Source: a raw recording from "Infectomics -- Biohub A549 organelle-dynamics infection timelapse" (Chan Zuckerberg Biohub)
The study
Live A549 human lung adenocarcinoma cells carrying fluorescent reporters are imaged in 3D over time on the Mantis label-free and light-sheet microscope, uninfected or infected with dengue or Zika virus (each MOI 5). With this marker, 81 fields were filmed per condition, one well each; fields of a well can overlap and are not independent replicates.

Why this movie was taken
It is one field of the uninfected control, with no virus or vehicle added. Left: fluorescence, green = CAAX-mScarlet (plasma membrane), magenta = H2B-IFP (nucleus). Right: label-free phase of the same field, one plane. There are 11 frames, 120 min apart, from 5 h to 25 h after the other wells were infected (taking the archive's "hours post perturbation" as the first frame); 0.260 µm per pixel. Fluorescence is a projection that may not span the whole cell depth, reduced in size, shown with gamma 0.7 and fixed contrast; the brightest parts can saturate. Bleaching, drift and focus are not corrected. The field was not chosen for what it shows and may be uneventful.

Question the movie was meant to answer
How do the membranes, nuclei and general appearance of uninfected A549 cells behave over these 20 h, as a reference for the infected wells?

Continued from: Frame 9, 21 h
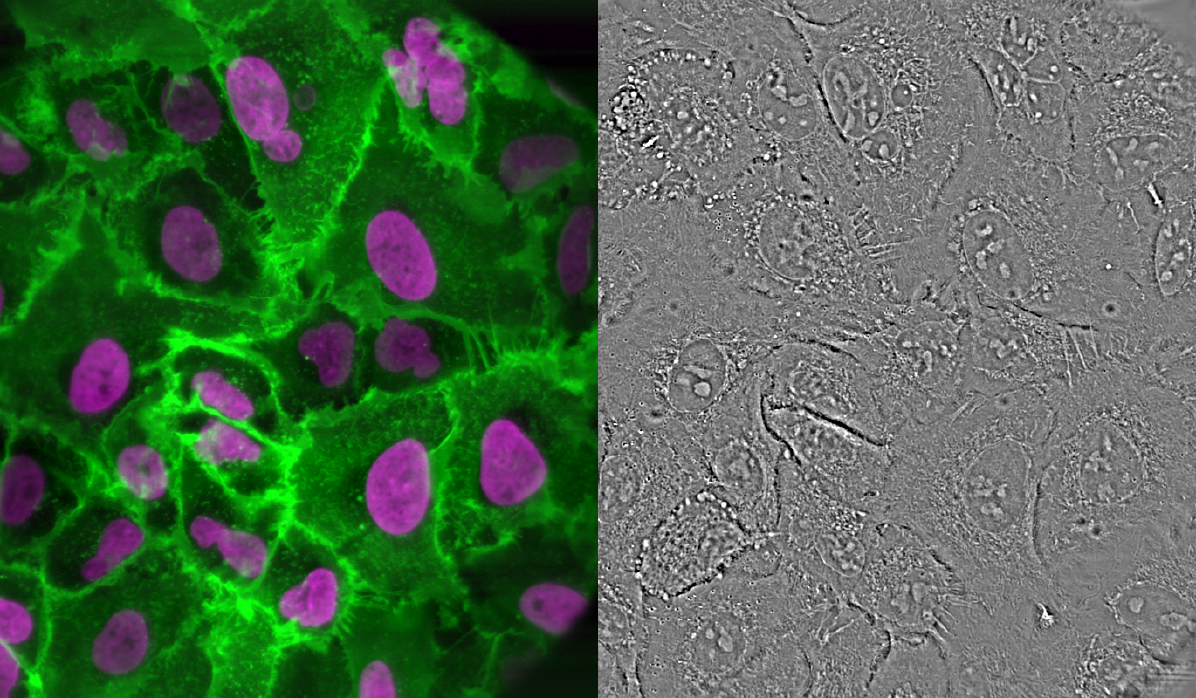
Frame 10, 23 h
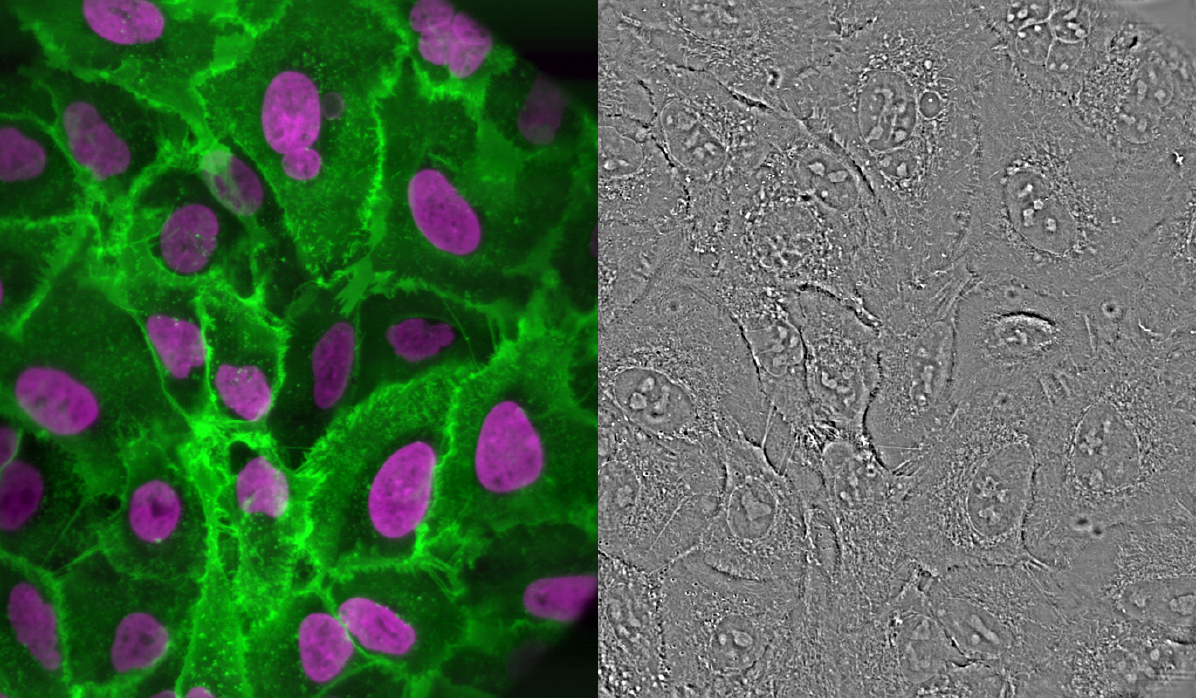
The young daughters are respreading into the layer as their nuclei rebuild, though not all at the same pace. The brighter sisters' shared edge has thinned to a spiky CAAX border, still a dark line in phase, and their larger nuclei sit further apart, about 22 µm between centres against 13 µm at 21 h. The left dim sister's lobed nucleus is now smooth and elongated, so its lobing was probably a normal stage of nuclear re-formation. Its partner's nucleus has become smaller and crinkled, with a dark rim in phase; it may be lying higher, squeezed or in early decline, but there is no fragmentation or blebbing to call death.

Elsewhere cells still crawl and overlap. A dim nucleus beside the probable daughter lies under a neighbour's ruffled membrane, and a flat, toothed CAAX fan spreads where several cells meet. The probable daughter has migrated with its lobe and separate body intact. The multilobed cell has drifted to the field edge, its lobes still clustered, again favouring one abnormal cell. Lower-left nuclei have rearranged too much to confirm the possible division there.

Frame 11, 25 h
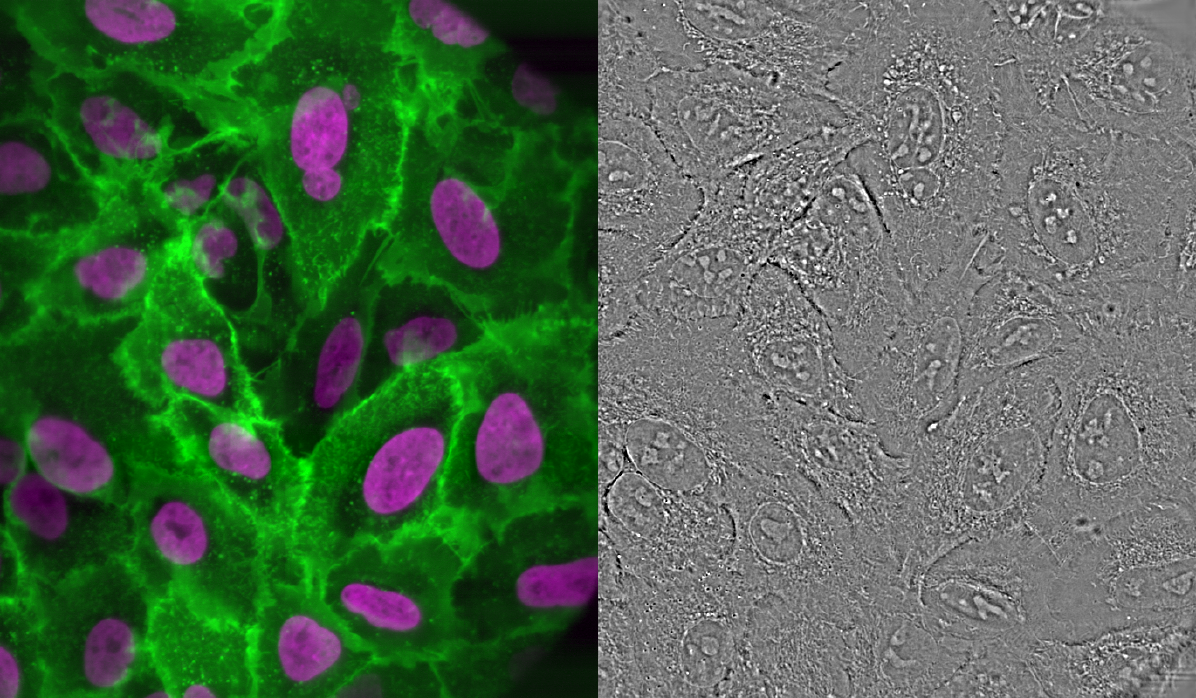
One more cell has probably divided beside the lobed-nucleus cell, so the layer is still proliferating at 25 h. A round, dim nucleus with coarse granules in phase at 23 h, plausibly prophase, has given way to two smaller, irregular, similarly dim nuclei, as expected of daughters early in G1. Mitosis itself was missed, and crowding makes the parentage uncertain.

The brighter sisters may have parted: the left one seems to have crawled away toward the upper left, while the right one has spread a broad, ruffled membrane into the space, its spiky right edge preserved. With several similar nuclei moving here, their identities are uncertain; if the tracking is right, young contacts can be given up within hours.

The crinkled dim sister's nucleus is now larger and smoother and has lost its dark rim, so my suggestion of early decline looks wrong; transient squeezing or height fits better. The lobed nucleus keeps its attached lobe and separate body. The multilobed cell is leaving the field, its fate unknown. Over 20 h, this field shows migration, probable divisions and nuclear abnormalities without infection, but no clear death.

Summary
These uninfected A549 cells built a crowded, nearly continuous layer by crawling, spreading and dividing. Ruffles and spikes marked by CAAX-mScarlet extended or trailed at free edges. Bare substrate fell from roughly 14% of the field at 5 h to about 5% at 11 h and almost none by 15 h. Where cells met, these edges became spiky ridges and then sharper borders by 13-15 h, though contacts still loosened and cells overlapped. Visible nuclei rose from about a dozen at 5 h to rather more than twice that at 25 h, counting those cut by the edge, from probable divisions and from cells entering the field. Probable divisions fell at 5-7 h, 17-19 h, 19-21 h (paired, matched nuclei in the centre and probably at upper left) and 23-25 h. Because mitosis is short relative to the 2 h interval, most were inferred from sister-like nuclei. One cell rounded with condensed, rod-like chromatin at 17 h and respread with four clustered nuclear lobes by 19 h. Young nuclei were often lobed or crinkled, and at least two later looked smoother. No clear death was seen, apart from possible debris at 9 h.

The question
Partly answered. Membranes go from ruffled free edges around gaps (5, 11 h) to mostly shared borders (15, 21, 25 h). Most nuclei stay oval with clear nucleoli, but lobing, apparent micronuclei and rounding also occur without infection (15, 17, 19, 21 h), so none of these alone should be read as a viral effect; another uninfected field of this well also holds a multilobed nucleus. In phase, most cells stay flat and granular around the nucleus, without visible widespread vacuolation or detachment. This is one field with cell traffic and coarse timing, so it cannot give division or death rates. Saturation at 5 h, dimming that fits bleaching, and incomplete depth limit comparison of H2B-IFP intensity.

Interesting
1. A probable daughter kept a nuclear lobe and a separate H2B-positive body from about 9 to 25 h. The lobe appears to contain nucleolus-like material in phase (11, 19, 25 h), so it may hold ribosomal-gene chromosomes. I am fairly confident of the lobe, but less so that the body is a micronucleus or that missegregation made either, since buds can also protrude from interphase nuclei [PMC2851613]. Lamin B1, centromere and DNA staining would test this.

2. The cell that rounded at 17 h probably became one multilobed cell (19-21 h), through slippage, multipolar segregation or failed cytokinesis. Four lobes would suit a multipolar mitosis; in drug-stressed HeLa cells all 16 tetrapolar mitoses gave multinucleated cells [PMC2851613]. Moderate confidence; closely apposed daughters remain possible. Imaging chromatin and tubulin every few minutes, then measuring DNA content, would distinguish these.

3. Several nuclei divided or were re-forming at 17-21 h, and the lobing of some resolved by 23-25 h. They lay in a central patch but also toward the right and upper-left edges, so chance or a field-wide rise is as likely as shared ancestry synchronising neighbours. Low confidence in synchrony, moderate in smoothing. Lineage tracking with a FUCCI reporter and lamin imaging across many fields would test both.

